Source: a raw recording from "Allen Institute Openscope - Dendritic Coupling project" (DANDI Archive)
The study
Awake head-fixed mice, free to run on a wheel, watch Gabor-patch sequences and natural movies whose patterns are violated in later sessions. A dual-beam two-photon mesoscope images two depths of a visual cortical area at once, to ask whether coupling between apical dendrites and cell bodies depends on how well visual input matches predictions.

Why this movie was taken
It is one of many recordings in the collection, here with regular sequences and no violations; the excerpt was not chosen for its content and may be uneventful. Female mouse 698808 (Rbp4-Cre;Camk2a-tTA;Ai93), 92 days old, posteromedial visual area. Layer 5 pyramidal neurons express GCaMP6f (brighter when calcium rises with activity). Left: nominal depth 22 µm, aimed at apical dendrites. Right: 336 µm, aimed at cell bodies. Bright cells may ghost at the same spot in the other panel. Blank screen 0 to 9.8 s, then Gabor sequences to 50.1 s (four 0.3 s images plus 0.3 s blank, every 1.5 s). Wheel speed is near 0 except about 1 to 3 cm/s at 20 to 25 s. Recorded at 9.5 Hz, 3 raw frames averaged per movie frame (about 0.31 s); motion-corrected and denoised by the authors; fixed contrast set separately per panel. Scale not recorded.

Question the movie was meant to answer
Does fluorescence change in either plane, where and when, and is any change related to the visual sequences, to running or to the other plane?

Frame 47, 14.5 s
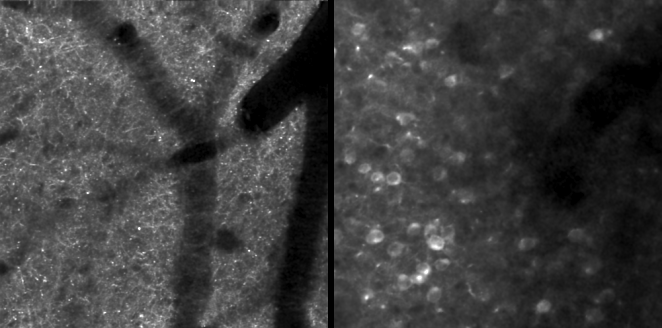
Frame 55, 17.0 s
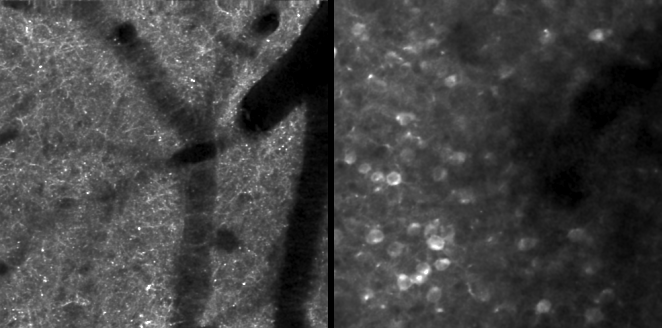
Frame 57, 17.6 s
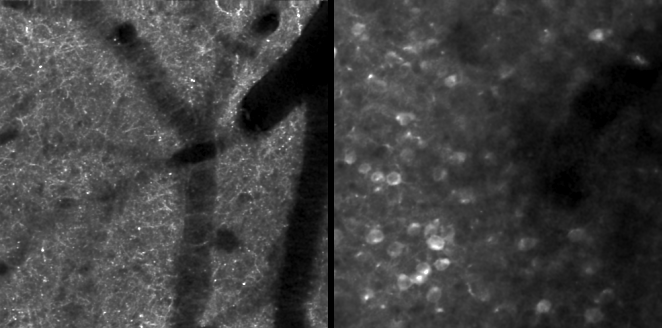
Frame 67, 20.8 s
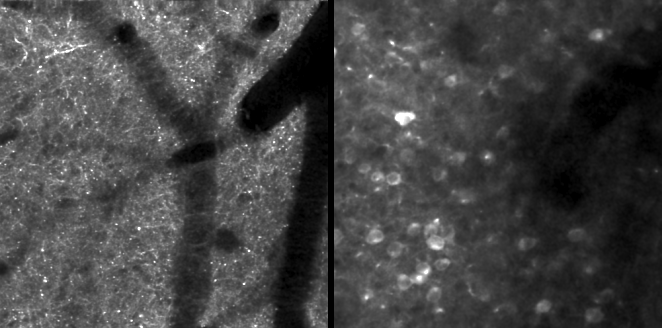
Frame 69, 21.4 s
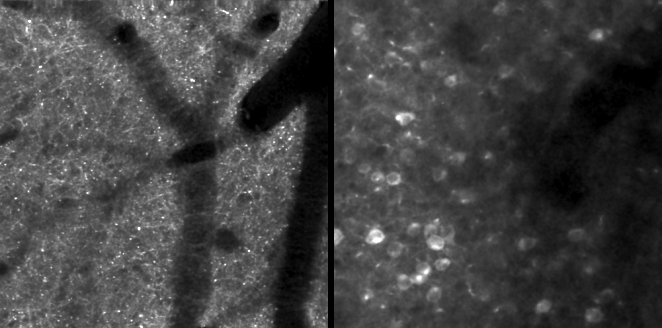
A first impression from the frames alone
One layer 5 soma starts all its strong rises in the fourth Gabor, but skips most sequences. Seen: strong rises begin at 12.3, 21.4, 37.8, 45.4 and 49.8 s, each about 1.0 to 1.1 s after a sequence starts. A modest rise at 42.2 s also falls in a fourth Gabor. The gaps are close to whole numbers of 1.5 s cycles. Inference: the cell either prefers the fourth image or needs a build-up over the sequence or anticipation of its end, with an unreliable gate. It stands out because neither plane as a whole follows the cycle. The cell was picked afterwards, so the chance estimate is only a guide.

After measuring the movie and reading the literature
Cell's strongest flashes come late in picture sequences
In one 50-second clip, all five strong flashes of one deep-layer brain cell began late in a repeating picture sequence, while most repeats drew no response; five events are few, weaker flashes fit less well, and the same cell did not keep this timing on two other days.

One layer 5 cell in the posteromedial visual area had five strong rises during Gabor sequences, and 5 of 5 began late in the 1.5 s cycle. Their first bright frames lie 0.99 to 1.13 s after sequence onset; interpolated onsets lie between 1.13 and 1.22 s. That timing is seen. Its cause is not tested, because the image and orientation of each repeat are not in the files.

The evidence is narrower than the first reader's wording. Counting every detected onset, 7 of 9 are late and the locking fails correction for 13 cells (0.48 by frame time, 0.89 interpolated). For strong events chosen at 30 to 50% of the largest rise it survives correction over 13 cells or all 77 ROIs, with or without interpolation, and the uncorrected result survives loss of any one event. The cut-off was set after seeing the trace.

The processing is unlikely to have made it. Simulated random onsets passed through the same 3-frame averaging and interpolation spread evenly over the cycle. Drift is negligible, clipped pixels do not carry the rises, and neuropil changes little. The excerpt is a real limit: 27 of the session's sequences, with the last event cut by the clip end.

The likeliest cause, about 60%, is ordinary tuning. In the companion V1 dataset each sequence takes one of four mean orientations, and Gabor positions differ among images and sessions. If the same holds here, a cell preferring one orientation in one late image would answer about a quarter of sequences; it gave late responses in 7 of 27. Chance and selection are about 20%.

The same soma was found by eye on two other days. Five days earlier it had two Gabor events, one late, plus three small rises in the blank. Twenty-six days later 0 of 6 onsets were late, a different phase from the main movie (p = 0.006). A fixed preference for the last position is therefore not supported, though block type also differed. In that later movie 6 of 21 ROIs locked at their own phases (uncorrected), but none of the testable ROIs in the other two testable Gabor movies did so (0 of 11, 0 of 3).

No build-up precedes responses (p = 0.69, 7 against 20 sequences), but power is low. A gate is not excluded; responses bunch late, as random placement would one time in five, and other cells do not share them. Late C, D-onset and D-offset responses cannot be separated.

The nearest opened paper, PMC10192216, describes single-cell traces to each sequence in V1. What remains new is one further example in PM.

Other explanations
- Chance and selection of a striking cell, about 20%. For: five strong events, chosen afterwards, weak when all onsets count, late timing not repeated on other days. Against: strong-event locking survives correction over 13 or 77 ROIs at 30 to 50% cut-offs and loss of any event (loss uncorrected).
- Unreliable gate or state, about 10%, and could add to tuning. For: 5 of 7 late responses fall within 9 cycles, but chance gives this 20% of the time; the 21.4 s event overlaps running. Against: median correlation with other cells across sequences is -0.05.
- Build-up or anticipation, about 6%. No climb seen before responses: median slope -31/s against -20/s before the 20 skipped sequences, p = 0.69. Only 7 responses, so weak power, and subthreshold build-up is invisible.
- Motion, clipping, neuropil or averaging, under 4%.
Within the visual reading, a late response to C, the onset of D and the end of D cannot be separated: frames average 0.315 s, stamps may mark start or centre, and onset times are rounded to 0.1 s.

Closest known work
Nearest: PMC10192216 (opened, passages). Same: mouse line, GCaMP6f, the 1.5 s A-B-C-D-grey design, single-ROI traces per sequence. Differs: V1, and somata and dendrites recorded separately. Left as new: one PM soma with late strong rises; no new principle.
- PMC10860604 (opened, passages): same stimulus in V1, regular against violating sequences over days; averages across sequences in the passages read.
- PMC13496207 (opened, passages): PM and parietal ramping explained by intrinsic timing rather than prediction; layer 2/3, audiovisual stimuli.
- PMC9981605 (opened, passages): expectation changes V1 orientation responses; rotating gratings.
- PMC7018721 (opened, passages): sparse, trial-variable V1 responses to natural images.
- PMC12803279 (not opened): five-item sequences in V1.

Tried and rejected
- Second late-locked cell at (108,263): weak locking (p = 0.04 with 8 onsets; 0.08 with 9), and its responses do not track the target's (r = 0.12).
- ROI at (222,92): p = 0.006 from 4 onsets, not significant over 13 cells; rises are only 14 to 45 units.
- Population sharing of the responding sequences: none seen.
- Whole-plane cycle: deep plane not clear (36% of test periods as strong), superficial suggestive (6%). Superficial ROI onsets pile up at 0.3 to 0.6 s (67 of 188), but ROIs share events.
- Left panel at the same spot: weak and mixed, crosstalk possible.
- A surplus of locking in other Gabor movies: not found in 3 of 4.

